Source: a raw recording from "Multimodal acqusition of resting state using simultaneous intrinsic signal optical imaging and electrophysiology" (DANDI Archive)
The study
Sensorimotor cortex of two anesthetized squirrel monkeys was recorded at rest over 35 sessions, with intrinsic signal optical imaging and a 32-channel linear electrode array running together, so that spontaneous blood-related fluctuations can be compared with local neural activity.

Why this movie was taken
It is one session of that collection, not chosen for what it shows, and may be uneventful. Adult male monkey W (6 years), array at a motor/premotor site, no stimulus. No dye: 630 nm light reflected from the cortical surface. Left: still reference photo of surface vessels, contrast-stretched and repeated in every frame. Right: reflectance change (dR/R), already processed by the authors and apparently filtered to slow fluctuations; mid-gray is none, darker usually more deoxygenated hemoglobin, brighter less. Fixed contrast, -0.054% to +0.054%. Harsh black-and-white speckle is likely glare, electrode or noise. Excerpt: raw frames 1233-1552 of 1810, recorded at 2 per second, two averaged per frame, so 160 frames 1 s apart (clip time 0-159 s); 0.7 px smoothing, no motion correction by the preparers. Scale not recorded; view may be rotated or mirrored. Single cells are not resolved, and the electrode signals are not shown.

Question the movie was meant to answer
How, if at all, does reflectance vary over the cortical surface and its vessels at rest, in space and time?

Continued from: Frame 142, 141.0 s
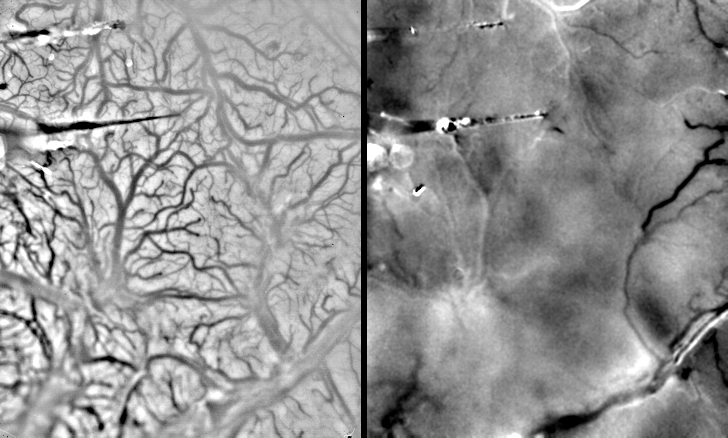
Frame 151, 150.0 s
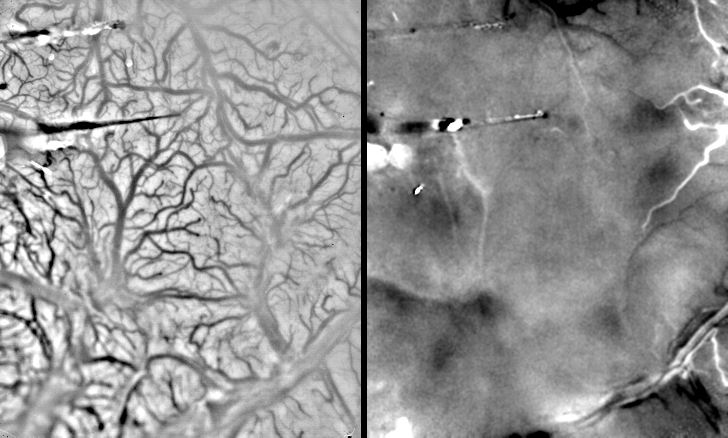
Better-oxygenated blood returns to the outer tributary while its neighbouring tissue loses oxygenation. The tributary loses its darkness by 144 s, turns bright at 146 s and is strongly bright by 150 s, but parenchymal foci beside it darken from 147-148 s, so its blood probably comes from more distant beds. Its bright signal has not yet entered the branching vein's stem, which fades and stays faintly continuous with another, darker branch; that feeder probably dominates the stem's mixture for now. The deficit beside the stem dissolves by 148 s.

In the array's tree, deoxygenated blood darkens one side of the stem by 144 s while its other side stays bright, again suggesting unmixed streams. The probe-side limb brightens at 146 s while the other limb stays dark; brightness then descends to the confluence by 150 s, as drainage predicts. Dark vessels meeting the confluence by 144-146 s precede a broad tissue deficit there, perhaps as local supply falls.

The top vein's thick end darkens, then its inner stem brightens. Widespread reversals, including the trunk's bands, keep pressure or movement possible.

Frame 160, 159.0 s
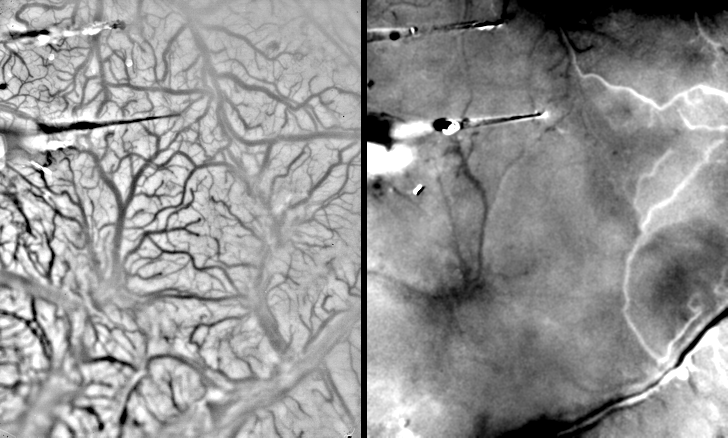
Better-oxygenated blood advances down two venous trees in the order drainage predicts. In the branching vein, the outer tributary is already bright while the stem stays dark through 154 s. The stem turns faintly bright by 156 s, and by 158-159 s tributary and stem form one bright path to the trunk, confirming that they connect. Tissue between stem and trunk darkens from 152 s, most around 156-158 s, so the stem again reports its upstream beds rather than adjoining tissue. Tissue around the tributary lightens by 158 s.

In the top vein, brightness extends inward from the outer branches at 154 s and nears the thick end by 158 s, beside still-dark inner twigs.

The array's tree deoxygenates: limbs and stem are neutral near 156 s and dark by 158 s, after the confluence.

Opposite field edges diverge and the trunk's bands sharpen, so tilt, fluid or pressure may contribute. Territories at rest thus keep distinct phases relative to the field's average. What drives them remains unresolved without the electrode signals.

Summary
Cortical tissue takes oxygen from capillaries, arterioles set the supply, and pial veins collect the mixed result. At 630 nm, deoxyhemoglobin dominates absorption, so veins report the balance between supply and use in the beds they drain. Over 159 s with no stimulus, that balance never settled. The branching vein near the trunk carried better-oxygenated blood around 0-6, 45, 64, 97-106 and 159 s, and more deoxygenated blood around 15, 28, 55, 77, 115 and 140 s. The array's tree kept another timing: bright near 9, 67, 115 and 140 s, dark near 49, 84, 106 and 159 s. Parenchyma changed in broader patches, including strong deficits beside the branching vein near 55 and 107 s. Most of the power has periods of 20-80 s, but the recording keeps only slow fluctuations of about 10-100 s, so their pace is partly set by filtering. Local arteriolar tone probably shapes much of this; neural drive, blood volume, systemic pressure and surface movement remain unseparated.

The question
The movie answers partly. Resting reflectance varies in a structured way: sharply along venous trees, more diffusely in parenchyma, with different phases in neighboring territories. Within a tree, feeders lead the stem by about 1 s on average and the stem changes almost at once along its length, as fast venous transit would allow; single swings still oppose drainage (99-106 s). The field's average is held almost constant, so a systemic swing cannot be seen or excluded, and opposite phases are partly forced: removing a global signal is known to create negative correlations [PMC4923135]. One wavelength cannot separate oxygenation from blood volume, and a small coherent movement probably adds a few percent of the fine-scale variation. Nothing here shows whether neural activity drives any swing; in anesthetized rats, vasomotion near 0.1 Hz was arterial and largely independent of it [PMC12715225].

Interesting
First, the stem follows its tributaries but not the tissue beside it. Tissue sometimes changed first (84-92 s), sometimes later (72-78 s), and over the whole clip their relation is no stronger than chance. The stem probably reports distant beds. Confidence is moderate; mapping drainage with an intravascular dye, then computing lags for each true territory, would test it.

Second, separate trees reversed in opposite directions around 110-115 s. Over the clip, the opposition between the branching vein and the array's tree is within chance, and removal of the shared signal would favor it. Confidence in any biological opposition is low; unfiltered data with blood pressure, end-tidal carbon dioxide and electrode power would help.

Third, blood appears to run in unmixed parallel streams. The outflow kept bright and dark bands side by side at 118-120 s while its tributaries differed, the branching stem's signal continues as one band along its side of the trunk, and similar paired bands occupy the same trunk in another session. Confidence is moderate; motion-corrected, multiwavelength imaging with dye entering one tributary could separate streaming from movement or caliber change.

